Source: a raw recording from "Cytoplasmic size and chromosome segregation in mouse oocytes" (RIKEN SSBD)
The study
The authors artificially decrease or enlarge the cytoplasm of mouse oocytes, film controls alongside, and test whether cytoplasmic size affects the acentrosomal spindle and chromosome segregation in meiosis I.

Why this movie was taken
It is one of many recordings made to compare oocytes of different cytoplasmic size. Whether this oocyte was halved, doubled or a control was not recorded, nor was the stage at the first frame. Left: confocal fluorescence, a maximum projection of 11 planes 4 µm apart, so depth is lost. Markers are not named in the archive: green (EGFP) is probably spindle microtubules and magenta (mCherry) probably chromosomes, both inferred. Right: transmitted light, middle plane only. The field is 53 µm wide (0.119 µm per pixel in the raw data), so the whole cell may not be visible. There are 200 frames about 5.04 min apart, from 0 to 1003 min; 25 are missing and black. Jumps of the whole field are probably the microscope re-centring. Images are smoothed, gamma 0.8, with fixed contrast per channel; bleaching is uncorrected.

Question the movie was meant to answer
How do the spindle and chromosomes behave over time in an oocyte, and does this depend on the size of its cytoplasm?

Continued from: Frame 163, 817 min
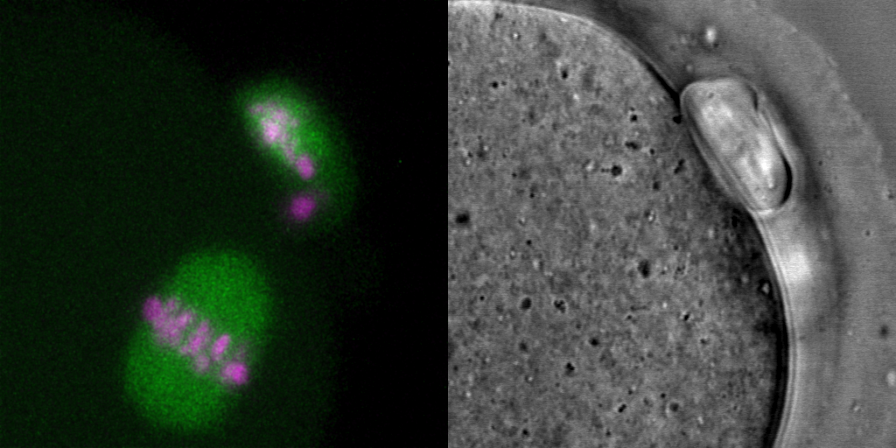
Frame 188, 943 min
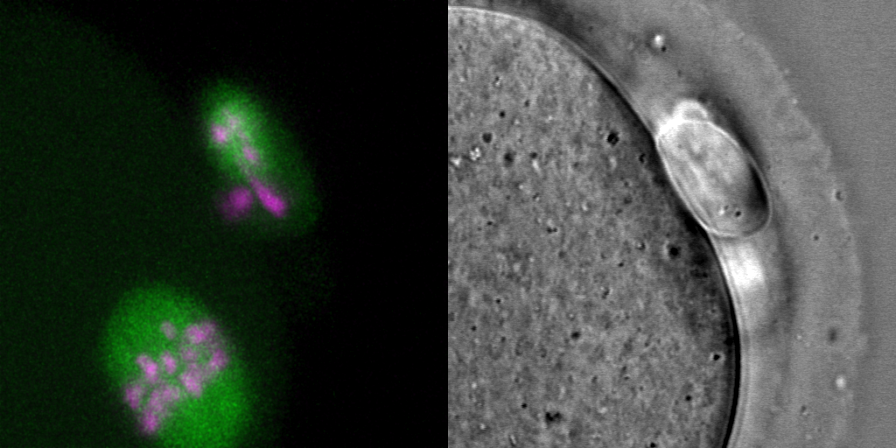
The oocyte keeps its meiosis II spindle bipolar without anaphase, but swings it steadily through roughly 100–115° in projection. The axis points toward the nearest cortex at 877–902 min, then keeps turning the same way until it lies obliquely along it. The polar body and visible cortex hold their orientation, so the spindle itself probably turns inside the cytoplasm. This weakens whole-oocyte rotation as the cause, though it could add to the tilt. Cytoplasmic flow or weak cortical anchoring might allow the turn; in other metaphase II mouse oocytes, actin-dependent polarity keeps the spindle off-centre and parallel to the cortex [PMC8448345].

The chromosomes, probably dyads, spread into an oval ring by 922 min as the spindle foreshortens to about 19–20 µm. They then re-form a loose belt, never two separating sets. The earlier compact plate was thus at least partly a hollow ring seen side-on, and secure metaphase II arrest remains unproven. The spindle's centre may approach the cortex by 2–3 µm.

Blebs appear and shrink at one end of the polar body, suggesting local cortical contractility. At its other end, chromatin extends into a microtubule-poor rod beside the separate mass, with no organized spindle.

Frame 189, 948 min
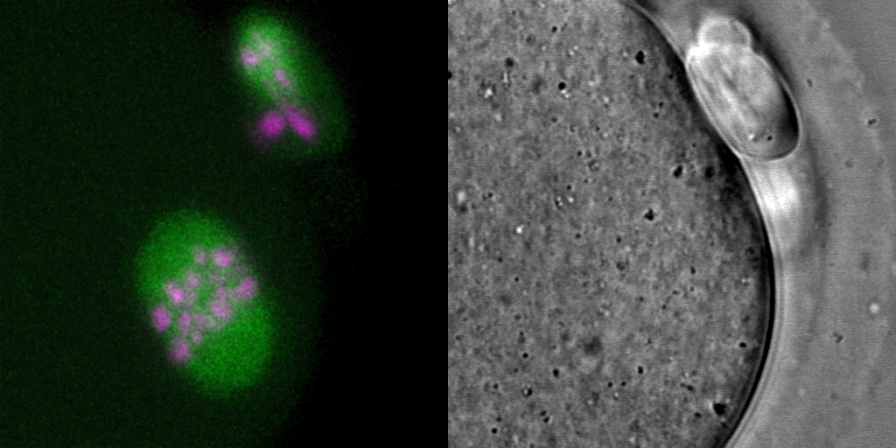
The oocyte keeps its meiosis II spindle bipolar and without anaphase, and the large swing seen earlier continues only slightly over these 5 min: the spindle axis turns roughly another 10°, while the chromosome belt holds its angle. Spindle, polar body and cortex all shift together, so this shift is re-centring rather than spindle migration. With both ends now in view, the spindle measures about 23 by 14 µm and lies obliquely along the cortex, about 6 µm away.

Its chromosomes, probably dyads, occupy a loose belt about 9 µm wide around the equator, with roughly a dozen bodies separable. No empty midzone divides them, so sisters have not segregated. A tilted chromosome ring or incomplete alignment could both explain the breadth, and secure metaphase II arrest remains unproven.

In the polar body, the bleb at one end widens from roughly 4 to 6 µm, probably through continuing local cortical contractility, though a focus change could contribute. The chromatin rod appears shorter and the separate mass brighter, most simply through a change in tilt or depth; neither gains a spindle.

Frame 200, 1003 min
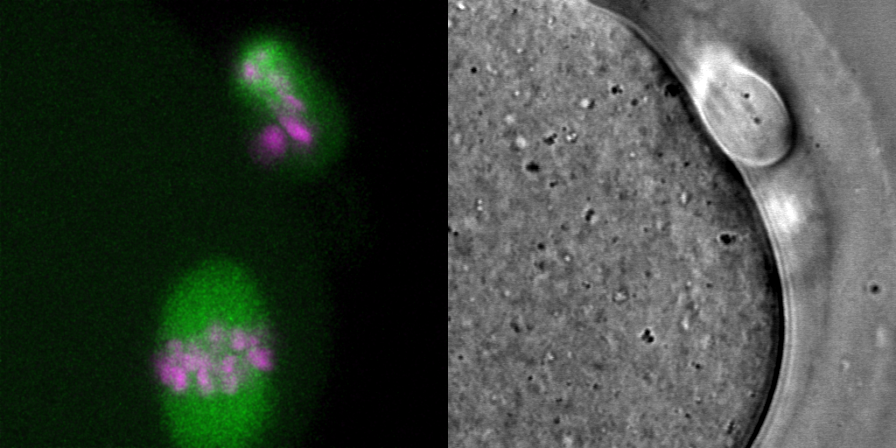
The oocyte ends the movie with a bipolar meiosis II spindle and no sister separation. About 340 min have passed since bipolarity became visible, against roughly 140 min from bipolarity to anaphase in meiosis I. This favours metaphase II arrest, probably Emi2-dependent, though a checkpoint delay remains possible.

The chromosomes, probably dyads, gather from two rows at 958–968 min into a 4–5 µm band by 983 min, then spread to about 7 µm by 1003 min. The spindle turns about 25° to lie along the cortex and appears to lengthen from 23 to 25 µm before one end leaves the field. A chromosome ring tilting through side view fits best; chromosome oscillations could contribute.

After 983 min the spindle moves about 5 µm farther from the polar body, without nearing the cortex, through cytoplasmic flow or oocyte rotation. The polar body's bleb blurs and is no longer distinct, possibly from focus; its chromatin still forms no plate. Without the treatment record, this oocyte alone cannot show a size effect.

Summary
This mouse oocyte converts one nucleus into a meiosis II spindle plus a small polar body, with no visible centrosome-like poles. Its germinal vesicle is intact at 30 min and gone by 40 min. From about 50 min the presumed microtubules grow among the chromosomes into a ball, probably through chromatin-driven nucleation, which is a bipolar barrel by 323 min. The bivalents form a plate by 403 min and separate between 449 and 459 min, probably after checkpoint silencing and APC/C activation. The polar body protrudes by 484 min, the central spindle narrows to 539 min, and its microtubule bridge is gone by 565 min; abscission was not proven.

Without a visible nucleus, new microtubules build a meiosis II ball from 549 min, bipolar by 655–660 min. The chromosomes, probably dyads, then stay around the equator without sister separation to 1003 min. This favours metaphase II arrest, though never with a steadily tight plate.

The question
The movie answers the question partly. The first half is clear for this oocyte: an acentrosomal spindle assembles slowly, aligns the bivalents (403–449 min) and separates two compact sets with no visible laggards (459–489 min). One small, dim chromatin body runs ahead of the outer set at 454–464 min, so an early-separating chromosome or a fragment cannot be excluded. Brief errors between frames, or small ones hidden by projection, could be missed, and chromosome number was not verified.

The size dependence is not answered, because the treatment is unknown and the oocyte exceeds the field. Its outline during meiosis I fits a diameter of very roughly 70–78 µm if spherical, within the 70–80 µm of ordinary mouse oocytes [PMC4728387]. It starts with one nucleus and keeps a zona, whereas two other recordings from the same day show no zona and one of them starts with two nuclei in one cytoplasm, so is probably fused. This suggests a control, but does not prove it.

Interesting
1. The polar body's chromatin separates into pieces by 590 min, and microtubules surround the main mass without forming a clear bipolar spindle. Its small cytoplasm may lack spindle factors, or it may be degenerating. The failure to organize is fairly clear; the cause is a guess. Test: label the membrane, DNA damage and spindle-pole proteins, or inject oocyte cytoplasm.

2. The meiosis II spindle swings about 100–115° in projection between 817 and 943 min while the polar body and cortex hold their orientation. Smaller turns from 716 min onward go mostly the same way. Cortical anchoring may be weak, or cytoplasmic flow strong. The turn is well supported; its cause is not. Test: track organelle flow in 3D and inhibit Arp2/3 or formins.

3. Anaphase I starts with the spindle roughly parallel to the cortex and about 6 µm away. The cortex bulges on both sides of a furrow at 464 min, yet by 484 min the spindle points outward into one main protrusion. In mouse anaphase II, furrow ingression plus attraction of each chromosome set to the cortex rotates the spindle in this way [PMC8448345]; the same may act here. Confidence is moderate, because tilt is hidden. Test: image in 3D every minute with actin and myosin markers, with and without blocking RhoA or Cdc42.

